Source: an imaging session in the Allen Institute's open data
# A motor cortex ensemble that falls quiet short of its goal

A thirsty mouse could draw a water spout towards its mouth with the activity of one neuron in its motor cortex. One large burst typically covered more than half of the 7 mm journey. But once the spout had come 4 mm, still beyond the tongue's reach, no new large burst began. The spout crept through the remaining distance largely on background fluctuations in the signal, and a different cell came on as the mouse began to lick. When that creep was too slow, the mouse was often left licking a dry spout about half a millimetre from success.

The neuron did not act alone. It belonged to a tightly synchronous trio that existed before the task began, and a fourth cell often announced the trio's bursts a sixth of a second ahead. Thirteen minutes of reward did not make the neuron more active, and by the end it was slower to fire. The session suggests an existing piece of cortical circuitry being switched on and off by the animal's situation, at moments that only partly suited the task.

## The circuit and the task

Layer 2/3 of motor cortex combines sensory and other long-range inputs through local excitatory and inhibitory connections, and passes the result to the deeper neurons that command movement. A brain-computer interface gives one of these cells, the conditioned neuron, a direct effect on the world. In a published version of this task, mice raised that neuron's activity within tens of trials, while most neighbours changed little (Daie and colleagues, 2026, bioRxiv preprint).

Here, 23 hand-picked cells were imaged 150 µm deep in the primary motor cortex of a male mouse about 100 days old. Their calcium-dependent fluorescence, an indirect measure of firing, was sampled 58 times a second. The records do not identify the cells' type or say how much training the mouse had received. It sat head-fixed in a tube, so running played no part.

After about 100 seconds of spontaneous activity came 69 complete trials. Each began with a tone. Whenever the conditioned neuron's fluorescence exceeded a fixed threshold, the spout advanced at a speed proportional to the excess. If it arrived within 10 seconds, a lick released water. About three seconds after each trial the spout withdrew. The mouse earned water on 45 trials, ran out of time on 23, and once failed to collect.

Signal sizes below are percentages above a cell's baseline fluorescence. A burst is a rise of more than 50%, and a large burst exceeds 120%. The conditioned neuron produced 111 bursts during the task, 56 of them large.

## The neuron falls quiet before the job is done

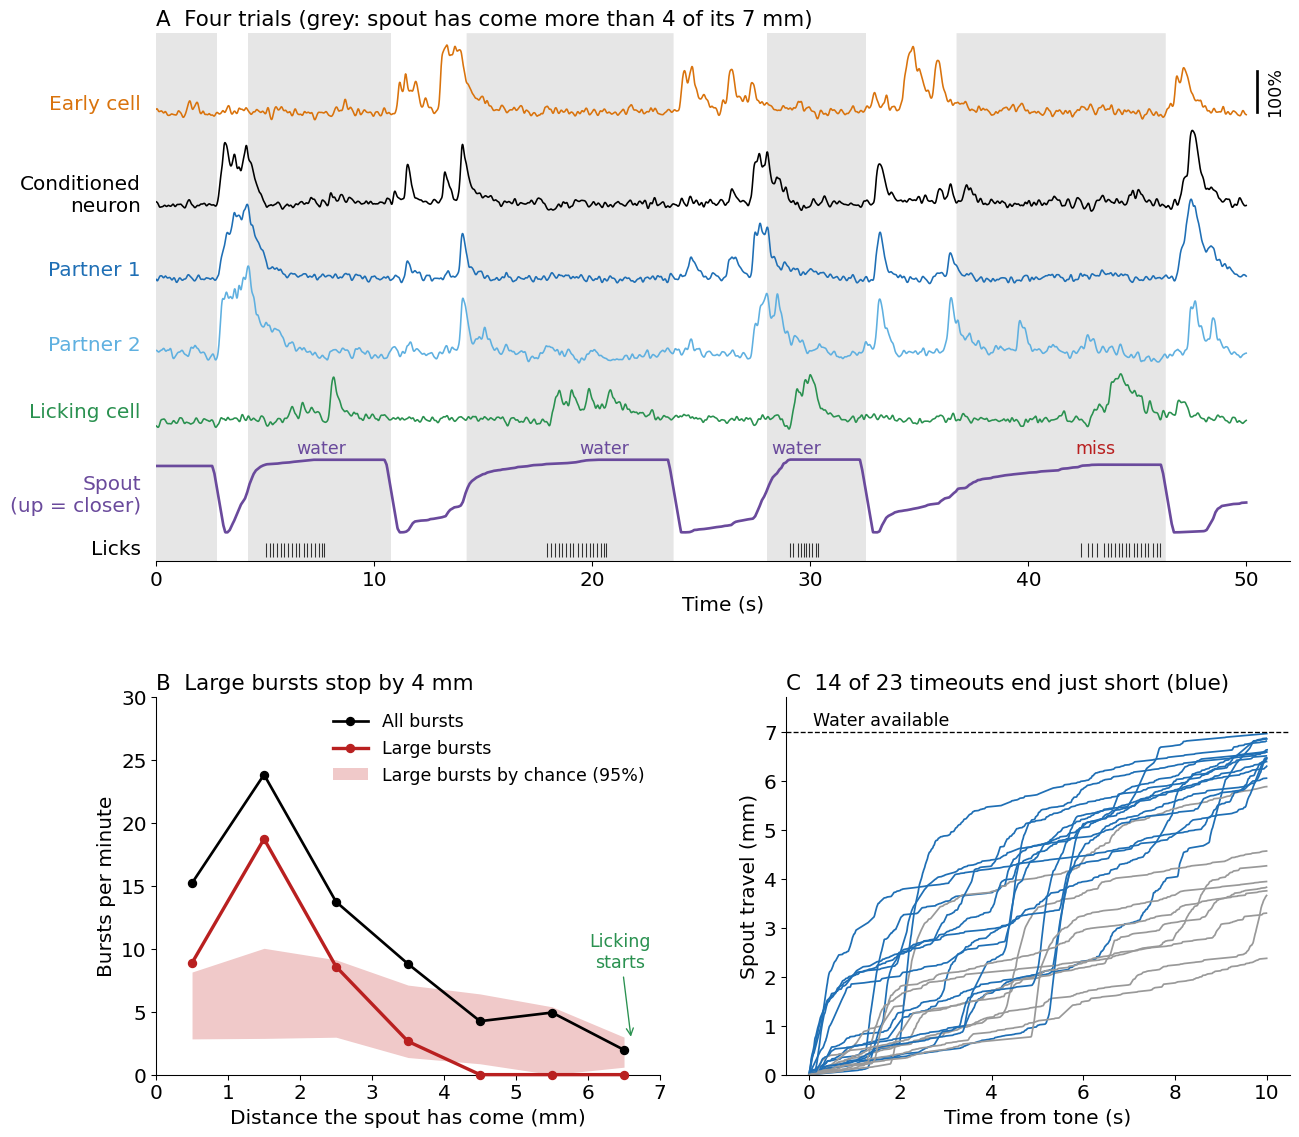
Most trials turned on a single event. Counting from the preceding withdrawal, 49 of the 69 trials held exactly one large burst, and only three held two. A large burst lasted about 1.3 seconds and carried the spout a median of 4.3 mm. A second one would usually have finished the trial, but it rarely came.

The neuron burst 17 times a minute while the spout was in its first 2 mm, and 1.9 times a minute in its last millimetre (panel B). The spout spent seven of the 13 minutes beyond 4 mm, and not one large burst began there. Some decline is inevitable, because the spout usually gets close only after a burst and bursts are spaced out. But the same activity slid in time against the trials put about 12 large bursts beyond 4 mm, and never fewer than four in 2,000 shifts.

Exhaustion after a burst does not explain this. Even eight seconds or more after its last large burst, the neuron produced 12 a minute with the spout in its first 4 mm, and none in two and a half minutes with it closer. Nor does drinking. The quiet set in while the trial was still running, and the spout passed 4 mm a median of 1.7 seconds before the tongue first touched it.

Licking bouts began at a median of 6.6 mm, before the rule counted the spout as having arrived. Of the 23 trials that timed out, 14 ended within the last millimetre, a median of 0.46 mm short (panel C), and on ten of them the mouse licked in vain. Even among the 45 successes, 34 were completed between bursts. The threshold lay so near the neuron's baseline that noise, small transients and the tails of bursts kept the spout creeping at about 0.4 mm a second, roughly a fifth of which came from a standing offset in the rig. Water came a median of 3.3 seconds after the last burst began.

That differs from the published pattern, in which most of the spout's movement fell in the second before reward. Here the final second of travel covered a median of just 0.55 mm.

One explanation is that the mouse senses the approaching spout, perhaps with its whiskers, and moves from trying to get water to waiting for it, and that this neuron belongs to the first state. Whether it then loses its excitatory input or is actively inhibited cannot be told from calcium signals. Delays may also have hindered learning, though that is a guess. The activity that earned the water was usually seconds old when the water came, and the interface sometimes stalled, passing on about one large burst in five between 0.15 and 1 second late.

## Three cells burst as one

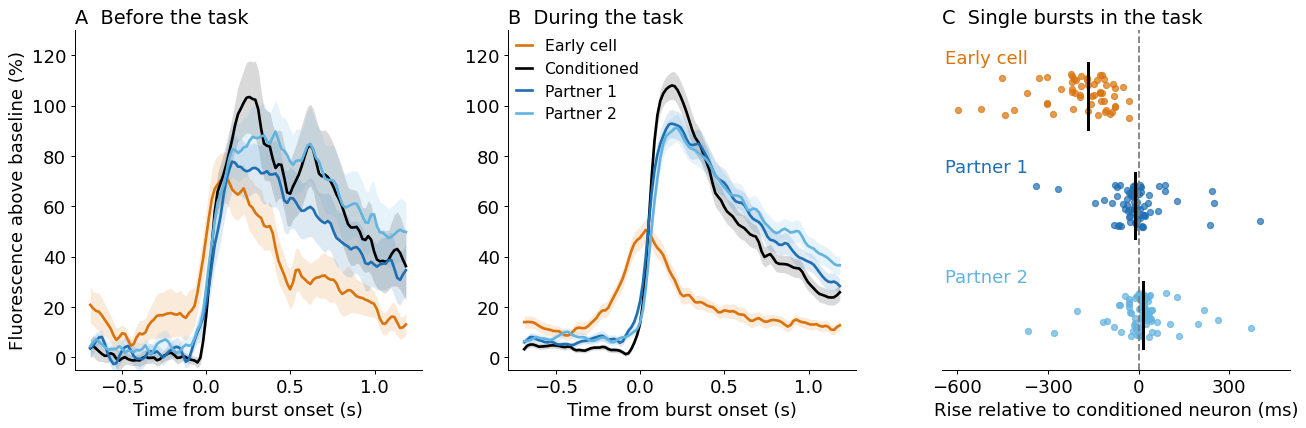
Two other cells followed the conditioned neuron almost event for event, although neither had any control over the spout. Both joined 54 of its 56 large bursts, and 78 of its 111 bursts of any size. Their signals correlated with it at 0.84 and 0.80, against a median of 0.19 for the other 20 cells. One partner rose a median of 11 ms before it and the other 13 ms after, both less than the interval between images. They also shared its silence. Each burst about 15 times a minute with the spout in its first 4 mm, and about once a minute or less beyond.

This session's rewards did not build the trio. Before the task the correlations were already 0.88 and 0.86, and both partners joined all ten large bursts. The wider pattern of which cells were active together also carried over, with a correlation of 0.71 between the two periods across all pairs.

The three signals are not copies of one measurement. Their moment-to-moment noise was almost independent, and the conditioned neuron had eight bursts in which both partners stayed quiet. Their coupling survived removal of the fluctuations they shared with weakly active cells, which argues against a common background glow. The brain hardly moved during the bursts. Without images, however, it remains possible that a partner is a dendrite of the same neuron. The cells were also picked by hand, so they say nothing about how common such trios are.

Strong shared input, perhaps amplified by connections among the three, is the probable mechanism. Any reward for this one neuron was in practice a reward for the group, and gave the brain little evidence about which member mattered.

## A fourth cell fires first

One cell, here called the early cell, rose ahead of the trio. It gave a measurable response in 56 of 99 well-separated bursts, and it came first in all 56, by a median of 170 ms (panel C above). On average it was already falling while the trio was still climbing. The lead was the same for bursts in mid-trial, far from any tone or withdrawal, so it is not just a quicker response to a shared stimulus. The cell also led in 12 of 14 measurable bursts before the task, by a shorter 85 ms.

The early cell did not dictate what followed. Only 33 of its 99 events were followed by a burst of the conditioned neuron within 0.6 seconds. That is well above the 13% expected by chance at the same spout distances, but it leaves two thirds with no sequel. It shared the trio's dependence on the spout: only seven of its events began beyond 4 mm, and just one in the last millimetre.

A lead of 170 ms is far too long for a single synapse. More plausibly, the early cell and the trio mark successive stages of some action, the first of which often occurs without the second. A shift of posture or a forelimb movement would fit, but body movements were not measured here. If so, the quiet near the spout has already set in at the earlier stage, upstream of the trio.

## The ensemble resumes as the spout departs

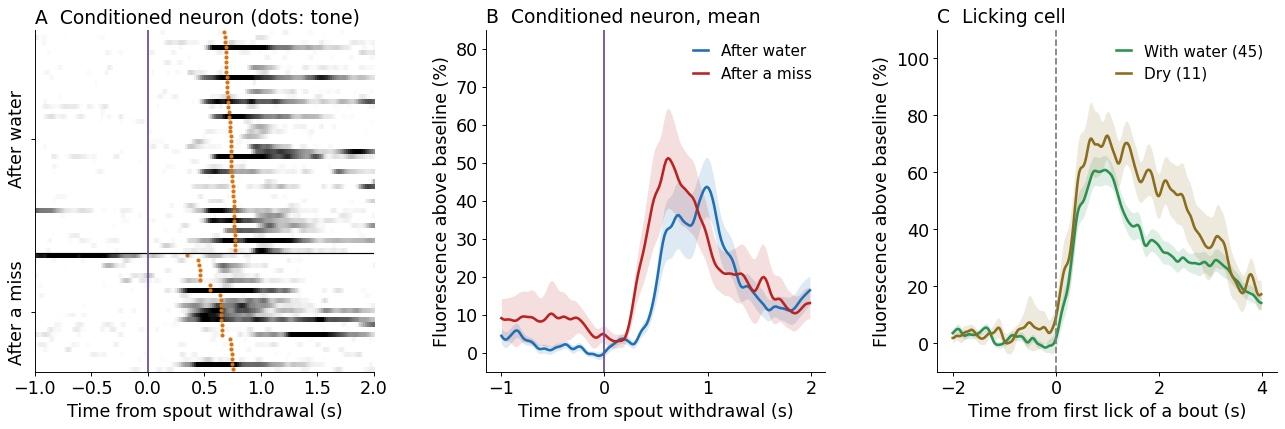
The tone officially opened each trial, but the neuron often did not wait for it. The spout began to withdraw about 0.7 seconds before the tone. A burst started within 1.25 seconds of 27 of the 69 withdrawals. Seventeen of these began before the tone sounded (panel A). The other ten began within about 0.2 seconds after it, so the tone may contribute too. Eleven of the 23 cells brightened around this moment, including the trio and the early cell.

Much of this may simply be the end of the quiet. The neuron's usual rate with the spout in its first 4 mm predicts about 23 such bursts. Withdrawal did set their timing, since all began between about 0.2 and 1 second after it and a lull followed. The pattern did not develop over the session, appearing on ten, nine and eight withdrawals in successive thirds. It may be a natural reaction to losing the spout, or a habit from earlier days.

The previous trial changed its timing more than its likelihood. Bursts followed 42% of withdrawals after unrewarded trials and 38% after rewarded ones. But they began at a median of 0.31 seconds after a miss and 0.53 seconds after water (10 and 17 bursts, p = 0.007; panel B). The gap remained among bursts that preceded the tone, at 0.26 against 0.45 seconds. A mouse that has just drunk may need longer to leave the drinking state. The comparison is small and was not planned, and after water the spout started closer and withdrew only once the neuron was quiet.

An early burst brought no clear advantage. The next trial succeeded 73% of the time with one and 60% without, a difference within chance.

## One cell follows licking, with or without water

While the trio was quiet, another cell came on. It had produced a single burst during the spontaneous period, yet it responded in 53 of the task's 56 licking bouts. Its signal reached half its peak 0.3 seconds after the first tongue contact and peaked at about one second. It was the most predictable cell in the sample. Task events and licking accounted for 46% of its variance in held-out stretches of the recording, against 13% for the conditioned neuron.

The stranded trials separate licking from reward, which normally come together. The cell averaged 68% above baseline early in the 11 dry bouts and 55% in the 45 rewarded ones, with no reliable difference (panel C above). When water arrived more than a second into a bout, it added nothing to the level already reached: 47% just before and 43% just after.

Reward-related responses have been reported in motor cortex (Lee and colleagues, 2022, eLife), and this cell would resemble one if only successful trials were considered. It more probably reports tongue and jaw movement, or the touch of the spout. Because it mostly rises after contact, it is unlikely to be what starts a bout.

Licking also moves the brain, and the image was displaced nearly three times as far during licking as at other times. That is unlikely to account for this cell. At comparably large displacements, it stood 49% above baseline with licking and 15% without.

## A third of the cells rarely burst

Eight of the 23 cells produced four or fewer bursts through 69 trials, 45 rewards and over 700 licks, although half of them often showed smaller rises. Such sparse firing is familiar in layer 2/3. These cells may serve movements that a mouse in a tube seldom makes, or their firing may produce too little fluorescence to register.

Their averages could nonetheless be mistaken for tuning. Seven of the eight changed reliably around licking, but by no more than 12%. Across the sample, eight cells outside the trio dimmed by 5 to 12% just as licking began. Movement of the brain through the focal plane is known to create false links between fluorescence and behaviour (Ryan and colleagues, 2020, Journal of Physiology). Changes of this size could be motion or altered activity in surrounding fibres, so they are not evidence that licking inhibits these cells. They are also far too small to have hidden the trio's bursts.

## Performance fell as the task hardened and the neuron slowed

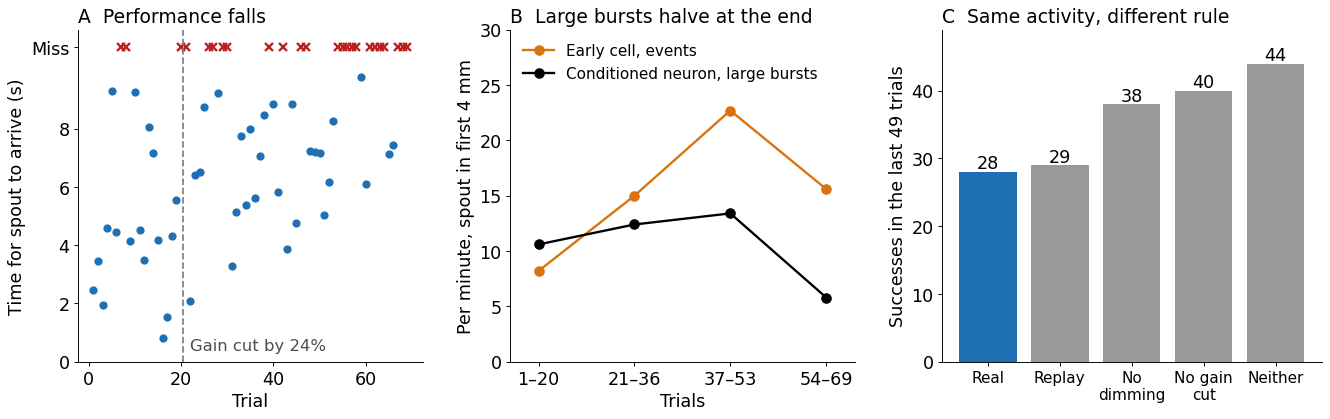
The mouse succeeded on 17 of the first 20 trials and on only 4 of the last 16. On successful trials the spout's travel time lengthened from a median of 4.3 seconds in the first 20 trials to 7.1 seconds afterwards. The conditioned neuron's mean signal across four successive blocks was 14, 14, 15 and 13% above baseline.

That flat average hides a late decline. In the last 16 trials the spout spent far longer at distances where the neuron normally fired, yet large bursts there halved, from 12 to 6 a minute (p = 0.02; panel B). The neuron's signal in the first four seconds of a trial fell from 23% to 10%, and both partners slowed too.

Two changes in the link between cell and spout also worked against the mouse. After about 20 trials the gain was cut by 24%, so the same activity bought less movement. The neuron's baseline fluorescence also sank by about 7% between the first and last blocks, while the threshold stayed put. The baseline had dipped and recovered before, and it tracked small shifts in the brain's position, so posture or arousal is a likelier cause than bleaching alone. Together these changes slowed the creep between bursts from 0.60 to 0.26 mm a second.

Replaying the recorded activity through the task's rule gives 29 successes in the last 49 trials, close to the real 28. The count rises to 38 without the dimming, 40 without the gain cut, and 44 with neither (panel C). Under the early conditions, then, even the slower neuron would mostly have succeeded, although a mouse under a different rule might have behaved differently.

The neuron spent 17% of the spontaneous period above the burst level, against 8% of the task, or 13% with the spout in its first 4 mm. Its spontaneous activity, adjusted for the later dimming, would have succeeded in about 80% of ten-second windows even at the reduced gain. That period was short and the neuron was presumably chosen for being lively, so this comparison flatters it. The timing of activity in the task did help: the real signal brought the spout home 46 times, against about 38 when it was slid in time against the trials (p = 0.002).

The early cell ended more active than it began, rising from 3 to 10 events a minute, or from 8 to 16 with the spout in its first 4 mm. Its events were followed by the conditioned neuron 43% of the time over the first 53 trials, but only 19% in the last 16. This could reflect attempts that failed to recruit the trio. It could equally be a return towards the resting state, in which the early cell fired 15 times a minute, as the mouse lost interest.

## What this suggests about the circuit

In this one mouse, the conditioned neuron was part of a ready-made sequence: an early cell, then a synchronous trio, active while the spout was far away and quiet once it was a little past halfway. The mouse earned water on most trials with that arrangement, and did not strengthen it when the task became harder. Thirteen minutes and 23 selected cells cannot show that it would never have learned.

The session does suggest that a neuron's usefulness to an interface depends on when its circuit is allowed to be active. Because the neuron itself moved the spout, nearness remains an inferred cause of the quiet. A simple test would be to start the spout at different distances. If nearness is what silences the ensemble, large bursts should stop at the same distance from the mouth, however far the spout has travelled.

